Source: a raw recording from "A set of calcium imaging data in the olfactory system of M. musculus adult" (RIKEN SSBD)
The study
In vivo two-photon GCaMP imaging (Olympus FV1000) of the adult mouse olfactory system, covering sensory neurons, their axon terminals in glomeruli, and mitral/tufted cells. The collection was made to compare activity under different nasal airflows (natural breathing, artificial sniffing, continuous flow) and during odors at several dilutions.

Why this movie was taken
It is one trial of many, labelled octylamine 1:100 with periodic airflow (one artificial sniff per 0.6 s); odor, dilution and airflow are inferred, mainly from file labels. The structures are inferred to be mitral/tufted dendrites in olfactory bulb glomeruli; the GCaMP variant is not recorded. Both panels show the same 509 x 24 µm strip, 0.66 µm per pixel. Top: fluorescence in gray, fixed contrast. Bottom: dF/F against the mean of 33-38 s, blurred 4 µm: black no change, red +30%, yellow +80%, white +150% or more, blue -25%, cyan -50%. The 377 frames are 0.106 s apart, each the mean of 3 scans, from 33.0 to 72.9 s of a 73 s recording. Stimulus times are unknown; there is no breathing trace and no motion or bleaching correction, so drift or bleaching can mimic signal changes. The trial was not selected for its content.

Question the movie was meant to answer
Does fluorescence along the strip change during an octylamine trial with periodic airflow, and if so where, when and in which direction?

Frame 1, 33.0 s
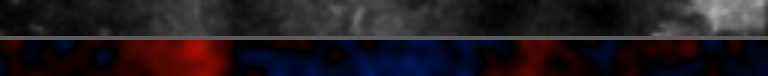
Mitral and tufted cells carry the olfactory bulb's output, and this strip probably crosses their apical dendrites where these branch into glomeruli. From other work, each glomerulus gathers axons of sensory neurons expressing one receptor type. These axons release glutamate onto the dendrites while periglomerular and short-axon cells restrain them, so GCaMP in a tuft can rise with excitation or fall when excitation or resting calcium drops. Airflow alone can also drive the bulb, because sensory neurons are sensitive to pressure changes in the nose [PMC8007577]. The trial asks which tufts respond to octylamine, an amine, as air is drawn through the nose every 0.6 s.

Resting GCaMP is uneven: patches about 50–150 µm wide, enough for one or two mouse glomeruli each, are separated by dimmer tissue, with the brightest tuft at one end and fine dendrite-like processes in the central patch. The tufts are not silent or in step. One patch, roughly 80–150 µm from the opposite end, sits about 12% above its own early mean (20% in places), while the central patch lies slightly below its mean and the brightest tuft is near baseline. This moment belongs to the baseline window, and in other trials of the same strip this patch also fluctuates under continuous airflow, so the rise probably reflects ongoing activity. The weak rise in dim tissue nearer the brightest tuft may be noise.

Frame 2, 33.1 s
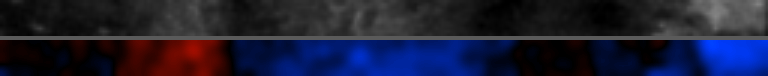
The brightest tuft loses fluorescence abruptly, going from near its early mean to about 20% below it within a single 0.1 s step, and the central tuft sinks too, to about 14% below its mean in the half facing the brightest tuft. The patch that was already raised stays up, so the whole strip is not simply dimming together.

This probably marks the gap between two inhalations: sensory axons release less glutamate, the dendrites clear calcium, and GCaMP unbinds it. A fifth of the signal in 0.1 s is quick but not out of reach, since GCaMP6f fell by half in about 140 ms in one mouse line [PMC4177405], though the variant here is unknown. The tissue shows no measurable sideways shift, and bright specks near the opposite end keep their brightness. A pure change in depth is harder to exclude, because the strip carries no calcium-independent label. Periglomerular inhibition could help the decay. One step cannot separate these; a dip repeating every 0.6 s would fit sniff-locked activity, which should then be missing when air flows continuously, as it is in such trials of this strip.

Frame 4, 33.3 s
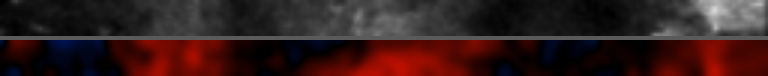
The brightest and central tufts rise together: over 0.2 s the brightest climbs from about 20% below its early mean to about 14% above, and the central one from about 14% below to 18% above in its half facing the brightest tuft. The central rise begins on that side while the other half is still at or below its mean, so this patch may hold two separately driven tufts. The already raised patch stays up.

A shared upswing at this speed could come from one inhalation: sensory axons release glutamate, the dendrites depolarize, and calcium enters, probably through NMDA receptors and voltage-gated channels. Passing the mean does not itself show an odor response, since that mean averages any ongoing rhythm. In other work, glomeruli differ in how soon glutamate arrives after an inhalation [PMC8059884], which could stagger the two central halves. The brightest tuft gains most along its border, but the tissue does not measurably shift, so a real difference within the tuft is as likely as movement. Another dip near 33.7 s would fit the 0.6 s airflow.

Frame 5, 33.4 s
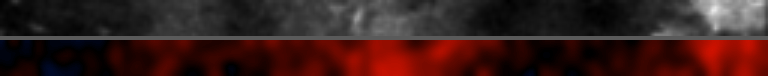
The tufts now part ways: the patch that had stayed raised since the start falls back, while the brightest and central tufts stay high. In one 0.1 s step the early patch drops from about 14% above its mean to about 6%. The central tuft remains about 17% up in the half facing the brightest tuft, its other half reaches about 10%, and the brightest tuft climbs to about 20%.

The airflow probably drives the brightest and central tufts, with the central far half reaching its peak slightly later. The early patch need not belong to the same rhythm. It could have its own phase of the sniff, but in other trials of this strip it wanders irregularly whether air is pulsed or continuous, so its fall may be the end of an ongoing burst, with calcium being pumped out.

The brightest tuft's gain now extends well beyond its sharp border and the tissue has not moved sideways, which makes movement a weaker explanation but does not exclude a change in depth.

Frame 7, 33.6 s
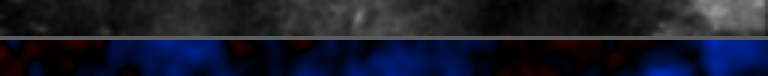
The airflow-driven tufts are on the falling side of a cycle. At 33.5 s the central and brightest tufts are still slightly above their means; by 33.6 s the half facing the brightest tuft is about 8% below, having been about 17% above 0.2 s earlier, and the brightest tuft is about 12% below, having been about 20% above. The early patch is already below its mean at 33.5 s and reaches about 7% below, but it began its fall separately and need not be leading the others.

The brightest tuft's previous trough was 0.5 s ago and it is still sinking, so a 0.6 s cycle is gaining support, though one cycle is not a rhythm. Between inhalations, sensory glutamate release would wane, perhaps helped by presynaptic inhibition, and the dendrites would pump calcium out. Falling below a mean that includes the peaks need not be active suppression.

The dim tissue beside the brightest tuft barely changes and the central process stays in place, which argues against uniform dimming or a sideways shift. The brightest tuft loses a little over a quarter of its signal in 0.2 s, within reach of a fast GCaMP, so movement is not needed to explain the speed.

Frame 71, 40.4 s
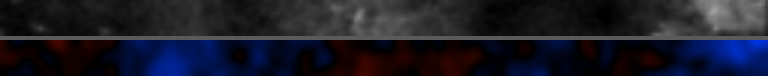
The brightest and central tufts keep cycling every 0.6 s, matching the artificial sniff, with no sustained octylamine response visible yet. The brightest tuft swings from about 25% below its early mean to 17% above, and each half of the central tuft by roughly 15% either way. The rhythm is nearly the same size in each cycle, and the averages stay within about 5% of where they began, so bleaching is slight.

Their phase order holds as well. The central half facing the brightest tuft leads it by about 30 ms, while the far half runs with it. Steady differences of this size fit sniff-driven glutamate input arriving with different latencies, as reported between other glomeruli [PMC8059884].

The early patch does not share the cycle. It drifts by about 10% either way, sometimes high and sometimes low when the others peak, which suggests ongoing activity insensitive to the airflow. The fine central process brightens and fades in proportion to the tissue around it, without shifting. Because the rhythm matches the pulsed airflow, breathing or heartbeat are poor explanations. Odor may not have arrived, or these tufts may not respond to it.

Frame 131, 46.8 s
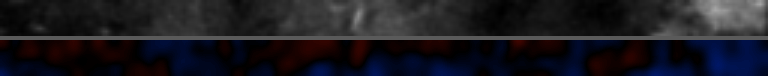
The central and brightest tufts keep their 0.6 s cycle with no sustained octylamine response, while the early patch goes on fluctuating by itself. In this cycle the central tuft swings from about 12% below its early mean to 13–17% above, and the brightest from about 16% below to 14% above, on its way to a deeper trough. These values match the earlier cycles, so the sniff-driven input is neither adapting nor growing.

The early patch rose to nearly 20% above its mean around 44.5 s, fell to about 9% below near 46.4 s, and now lies close to its mean. Such bouts have no fixed place in the sniff, so a low spell here is not a lost high phase and needs no odor-recruited inhibition. Ongoing bursting of the dendrites could produce them; a glomerulus whose sensory axons respond poorly to airflow would show little else.

The central tuft again rises first on the side facing the brightest tuft, supporting two separately timed inputs within this patch. Air reaching the nose every 0.6 s and moving sensory neurons' membranes, rather than odor, probably still sets the pace.

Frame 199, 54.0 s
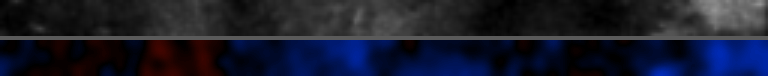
The tufts are still cycling without a sustained octylamine response, and the early patch shows another modest bout, rising to about 8% above its mean near 53.8 s and remaining just above it as the others fall. Larger bouts of about 15% came near 50.6 and 52.6 s. Their irregular spacing still fits ongoing activity rather than a second phase of the sniff.

The half of the central tuft facing the brightest one swings from about 15% below its mean to nearly 20% above. The brightest tuft falls to about 25% below and peaks about 13% up, while the dim tissue between them changes little. The brightest tuft's average is only a few percent lower than at the start, so it has neither bleached much nor adapted.

The sniff rhythm has kept both its period, 0.6 s, and its phase for the whole 21 s, to within about 10 ms. Free breathing or heartbeat would be expected to wander against such a clock, so the artificial airflow is the likely pacemaker. This probably reflects pressure-sensitive input from the nose, with odor not yet acting.

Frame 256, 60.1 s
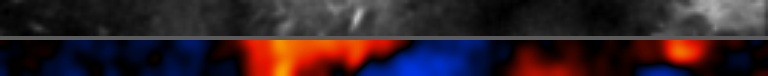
Octylamine almost certainly arrives at about 54.8 s, and three tufts answer within three tenths of a second. The brightest starts first, about 57% above its early mean at 54.8 s and 108% at 54.9 s. The far half of the central patch, away from it, reaches about 127% at 55.0 s. A dim patch between the two, probably another glomerulus, peaks about 75% up at 55.1 s, then falls back within about half a second and stays almost silent. A repeat trial shows all three responses at the same time, which makes chance movement unlikely.

The two strong tufts then respond to every sniff. The brightest peaks 84–99% up and returns to near its mean between sniffs; the far half peaks 83–103% up about 60 ms later and keeps a floor of about 10–25%, its calcium not fully cleared. This fits odor-driven glutamate input renewed by each inhalation, with little adaptation over these sniffs.

The half facing the brightest tuft keeps its ordinary swing of about 15% around its mean, and the early patch its irregular bouts, so neither is clearly excited or suppressed. The split supports separate tufts. The dark, soma-sized gap beside the brightest tuft was already there; the odor-lit dendrites around it now outline it, so it does not show a shift of focus.

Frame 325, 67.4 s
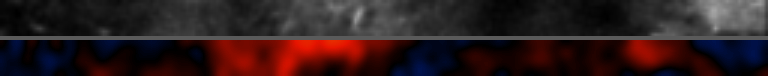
The odor response ends sharply and leaves different aftermaths in each tuft. After a last sniff peak at 60.4 s, 85% in the brightest tuft and 110% in the central far half, both collapse. The brightest drops below its early mean at 60.7 s, sinks to about 37% below by 61.3 s, then recovers over about 5 s; its sniff rhythm persists but is roughly halved at first. An undershoot this slow and reversible is not bleaching. Lost sensory glutamate release, adaptation, inhibition or active calcium extrusion could each cause it; elsewhere, mitral/tufted suppression nearly always came with reduced glutamate [PMC8059884].

At 60.8–60.9 s the central half facing the brightest tuft jumps about 34% and the early patch 24%, and the dim patch between the tufts climbs about 20–25% until about 62 s. These look like off-responses, which some bulb glomeruli show [PMC3578271].

The far half falls to its early mean by 61–62 s, then climbs again: by 67.4 s it swings between about 20 and 40% above. This is a second, slower rise, not calcium left over from the odor. The early patch has a larger bout, about 30%, at 64.3–65.0 s. By 67.4 s the brightest tuft is back in its early range, from about 10% below to 23% above.

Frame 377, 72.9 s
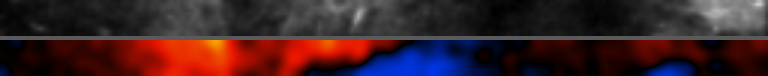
The far half of the central patch levels off in its second, slower rise, and the early patch starts a strong bout as the trial ends. From 68.8 s the far half swings from about 30% above its early mean to 55–68%. Three other trials of this strip, two under continuous airflow, show a similar late rise, so it is probably a delayed effect of the odor, such as residual octylamine or rebound, and focal drift is unlikely. The brightest tuft settles somewhat above its early level, averaging about 13% up, with swings from about its mean to 30% above.

The early patch, at its mean at 71.9 s, climbs from 72.1 s to about 33% by 72.6 s and stays near 30%. Similar bouts reached 25% near 69.7 s, so this is larger ongoing activity, not a floor held through each cycle or a fixed opposite phase.

The half facing the brightest tuft falls from about 20% up at 72.4 s to 17% below at 72.9 s. Its next upswing was due by then but does not come, and the brightest tuft barely rises either. The artificial sniffing may have stopped or slipped just before the recording ended, so this low is a missing input rather than lasting inhibition.

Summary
Each glomerulus pools sensory axons sharing one receptor type. Their glutamate excites mitral and tufted dendrites, while periglomerular cells restrain both partners. From 33.0 to 54.6 s the brightest and central tufts cycled every 0.6 s by roughly ±15–25%, with period and phase steady throughout. Two trials of the same strip with continuous airflow lack this rhythm before odor, so pulsed airflow probably drives it through pressure-sensitive sensory neurons [PMC8007577], not breathing or heartbeat. The tissue made no measurable sideways movement with it. The early patch fluctuated irregularly and did not follow the sniff.

At about 54.8 s the brightest tuft and the central patch's far half began ten strong peaks, one per sniff, of about 85–110% and 83–127%. A dim glomerulus-sized patch between them answered chiefly the first, by about 75%. The response ended at 60.7 s. The brightest tuft then sank to about 37% below its early mean and recovered over about 5 s, while the half facing it and the early patch jumped briefly. The far half returned to its mean by 61–62 s, then rose again to 30–68% after 68.8 s.

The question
Yes, fluorescence changes locally and in both directions. Increases from 54.8 to 60.7 s occur in the brightest tuft and the central far half, briefly in the dim patch; the central half facing the brightest tuft keeps its ordinary sniff cycle and shows no clear suppression. The main decrease is the brightest tuft's undershoot after the response. Onset, offset, undershoot and late rise recur at the same times in a repeat trial, so octylamine very probably causes them. Under continuous airflow the brightest tuft answers mainly the first moments, then averages near or below baseline, and the far half responds more weakly, so pulsed sniffing sustains the response. Stimulus times are not recorded and no blank trial was available. A sideways shift is excluded, a small change in depth is not, but it would have to repeat with the odor.

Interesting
1. Two strongly excited tufts have opposite aftermaths: the brightest undershoots while the far half later rises for over 10 s. Both recur in all three comparison trials, so confidence in the pattern is high and in the cause low. Elsewhere, mitral/tufted suppression usually came with reduced glutamate release [PMC8059884]; inhibition, calcium extrusion or residual odor are alternatives. A glutamate sensor imaged with GCaMP, plus an odor sensor, would separate these.

2. The central patch splits along the same oblique border: odor excites the far half while its neighbour keeps the airflow rhythm and jumps only at odor offset, by about 34%, as it also does in the repeat. Two glomeruli with different receptors are the likely reason, and off-responses are known in bulb glomeruli [PMC3578271]. The dim patch, driven at onset and again weakly after offset, may be another case, perhaps through fast local inhibition. Confidence is moderate to high for the border. Other odors, volumetric imaging and local GABA-receptor block would test it.

3. The early patch ignores the airflow rhythm and fires irregular bouts, which grow from about 15–20% to 25–33% after the odor. It may hold dendrites whose sensory axons respond poorly to airflow, with intrinsic bursting in tufted cells as one guess. Confidence is high that it is not sniff-locked, low about the source. Nostril occlusion and breathing, pulse and brain-state recordings could distinguish these.

